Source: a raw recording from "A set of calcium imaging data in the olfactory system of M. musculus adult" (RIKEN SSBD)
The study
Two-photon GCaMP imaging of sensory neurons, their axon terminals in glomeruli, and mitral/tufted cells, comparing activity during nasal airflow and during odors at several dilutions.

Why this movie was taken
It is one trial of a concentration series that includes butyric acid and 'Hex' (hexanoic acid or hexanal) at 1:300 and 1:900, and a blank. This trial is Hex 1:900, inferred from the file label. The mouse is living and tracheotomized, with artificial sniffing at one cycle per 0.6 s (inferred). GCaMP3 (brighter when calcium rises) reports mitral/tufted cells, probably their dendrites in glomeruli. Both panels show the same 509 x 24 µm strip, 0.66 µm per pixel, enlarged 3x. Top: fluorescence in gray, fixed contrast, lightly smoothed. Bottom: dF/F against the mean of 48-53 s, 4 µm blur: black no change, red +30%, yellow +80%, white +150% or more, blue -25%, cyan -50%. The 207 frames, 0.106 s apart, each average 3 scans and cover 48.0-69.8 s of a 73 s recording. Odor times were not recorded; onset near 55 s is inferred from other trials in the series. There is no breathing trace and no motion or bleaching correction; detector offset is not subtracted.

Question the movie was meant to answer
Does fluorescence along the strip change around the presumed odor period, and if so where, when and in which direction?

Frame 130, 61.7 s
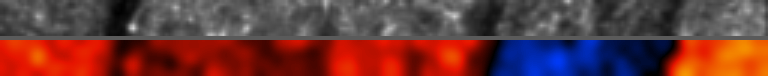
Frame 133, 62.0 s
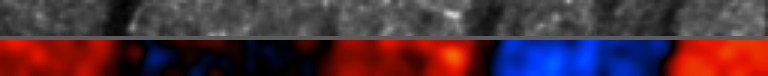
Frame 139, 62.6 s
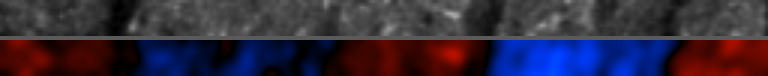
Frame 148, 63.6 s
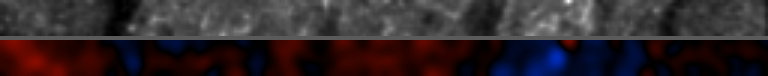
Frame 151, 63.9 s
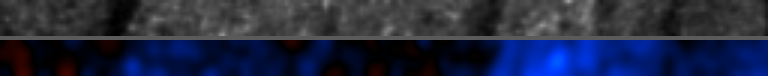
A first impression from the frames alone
The strongest Hex glomerulus stops first and skips a whole sniff pulse that weaker glomeruli still receive. Seen: the longest territory peaks at about 64% above baseline at 61.2 s, falls to about 15% at 61.7 s and reaches zero by 62.0 s. The intervening, outermost and far-end territories give a full pulse at 61.8 s, as large as any during odor, and fade over the next 1-2 s. The longest territory normally lags by only about 0.1 s, so lag cannot explain the loss. Established: if all glomeruli shared one odor time course and differed only in affinity, the most sensitive one should outlast the others as concentration falls. Inference: the order can be reversed if this receptor has a high threshold and fast unbinding but high efficacy, if the stimulus contains a second, more persistent component that drives the flanks, or if inhibition actively ends the response. The repeat at Hex 1:300 reported in the notes makes a random dropout unlikely.

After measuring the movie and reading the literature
Strongest odor responder stops before weaker neighbors
In one mouse, in both trials with the same odor, the most strongly activated patch of the smell centre stopped when the odor pulse presumably ended, while three weaker patches gave one more large response and then faded; the same weaker patches had also started more slowly, for a cause that was not tested.

No test of cause was possible here: the odor was not measured, its identity is unresolved, and inhibition and sensory axons were not examined. What follows separates what is seen from what is inferred.

Seen: a strip of mitral/tufted dendrites, probably in glomeruli, crosses a longest territory, which responds most strongly to Hex, and three weaker flanks. In both Hex trials of this one mouse, the longest territory gives eleven sniff-locked rises and none in the twelfth, falling from 0.64 dF/F at 61.23 s to zero just before 62.0 s at 1:900. All three flanks give a further large pulse, 6 of 6 territory-trials; in small blocks, 14 of 14 flank blocks and 0 of 8 longest-territory blocks per trial. The first reader's observation is correct, except that two flanks at 1:300 are somewhat below their maximum. Scan averaging, blur, motion and duplicate frames do not explain it, and the blank does not lose the pulse.

The reader missed that the flanks also start weakly: their first-sniff peak is 0.07-0.35 of plateau, against 0.72-0.74 in the longest territory. The two edges are not mirror images. Flanks lag by 0.2-0.5 s at onset and 0.7-1.1 s at offset, and fade over sniffs 13-14.

Inferred: a high threshold in the longest territory is unlikely because it starts first, and 'strongest' is not shown to be 'most sensitive', since its response hardly changes between the nominal dilutions. The flanks are not intrinsically slow to start, because two of them rise promptly to butyric acid in both trials; and the longest territory ends later with butyric acid than with Hex, though weakly. Timing thus depends on odor as well as territory. I favor, at 0.5, a drive to the flanks that builds and clears slowly at the periphery, through a sticky or second component, residue, metabolite or local clearance. Three results speak against a simple version: the unequal edges, flank pulses that peak earlier within each sniff than the longest territory, and sniff-12 drive that sometimes exceeds plateau. Inhibition ending the strong response remains possible at 0.2, supported by its dip below baseline.

The nearest paper opened, PMC8059884, already reports glomerular inputs with facilitating onset, including for hexanoic acid, and slow return after offset. What is left is a clear within-trial example of offset order opposing response strength, in two trials of one mouse. The source paper could not be read. Useful tests are odor measurement at the nose, sensory-axon imaging, inhibition block, and pure hexanal against hexanoic acid in a clean line.

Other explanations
(1) Inhibition ends long, or its silence disinhibits the flanks: 0.2. For: long's decay-corrected drive in sniff 12 is below baseline (-0.07 to -0.34 across 0.25-0.5 s decay), its baseline pulse is missing, and flank pulses can exceed plateau. Against: does not by itself explain the weak flank start; the fall also matches indicator decay; the blank far-end mean also steps up near 61.8 s. Not testable here.
(2) Valve edges fall mid-sniff, so early-phase flanks and late-phase long sample opposite sides: 0.12. For: would alter both edges. Against: flanks still respond in sniff 13 and partly in sniff 1; they catch sniff 1 of butyric acid strongly.
(3) Receptor kinetics, efficacy or facilitation for this odor at the flanks, with no second component: 0.15. Slow receptor unbinding or odor-specific facilitation would give a weak start and slow end. The reader's high-threshold form for long is disfavored, since long starts first. Strength is not shown to be sensitivity: long's peak is 0.83 at 1:900 and 0.87 at 1:300.
(4) Motion, splice, bleaching, display or flow artefact: <0.03.
(5) Light scatter from long: cannot give flank pulses while long falls, and far end is remote.

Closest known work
Nearest: PMC8059884 (opened, passages only): glutamate input to mouse M/T tufts. Same: glomeruli differ in time course for one odor, including slowly facilitating onsets (example hexanoic acid) and prolonged increases that return slowly after offset, and M/T calcium correlates with input. Left as new: only the particular case, a strongest glomerulus stopping at least a sniff before three weaker ones within the same trial; not found in the passages read.
PMC13684750 (opened, passages only; preprint): nasal conversion of esters and aldehydes to acids gives delayed responses in acid-sensitive glomeruli. Differs: delays of about 50-200 ms with weak sniff modulation; here strong modulation and slower edges.
PMC6768483 (opened, passages only): stronger responses need not be faster; no offset order in the passages read.
PMC3610170 (opened, passages only): apparent offset responses can come from sniff bursts; here the rhythm is steady and inferred to be artificial.
PMC6826284 (abstract; word search without match): doubts the chromatographic theory of olfaction.
PMC3761593 (Patterson 2013, title seen in a reference list; not available).

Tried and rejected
My own first reading, that onset and offset mirror each other by one sniff, was narrowed: edge-by-edge timing came out asymmetric and flank first-sniff drive at 1:300 reaches 0.38-0.50 of plateau (0.64-0.68 or more with an earlier, less well aligned sniff window). Also rejected: motion, duplicates, saturation, display scaling; low-pass filtering of long as a model of the flanks (best R2 0.76-0.78, below the best delay fits of 0.83-0.88); intrinsically slow flank onset; flow change as cause of long's missing pulse (blank). A word search in PMC4585128 found no match. Dose dependence was unusable because nominal 1:300 and 1:900 give nearly equal responses. Far-end offset with butyric acid could not be measured because it falls below baseline.

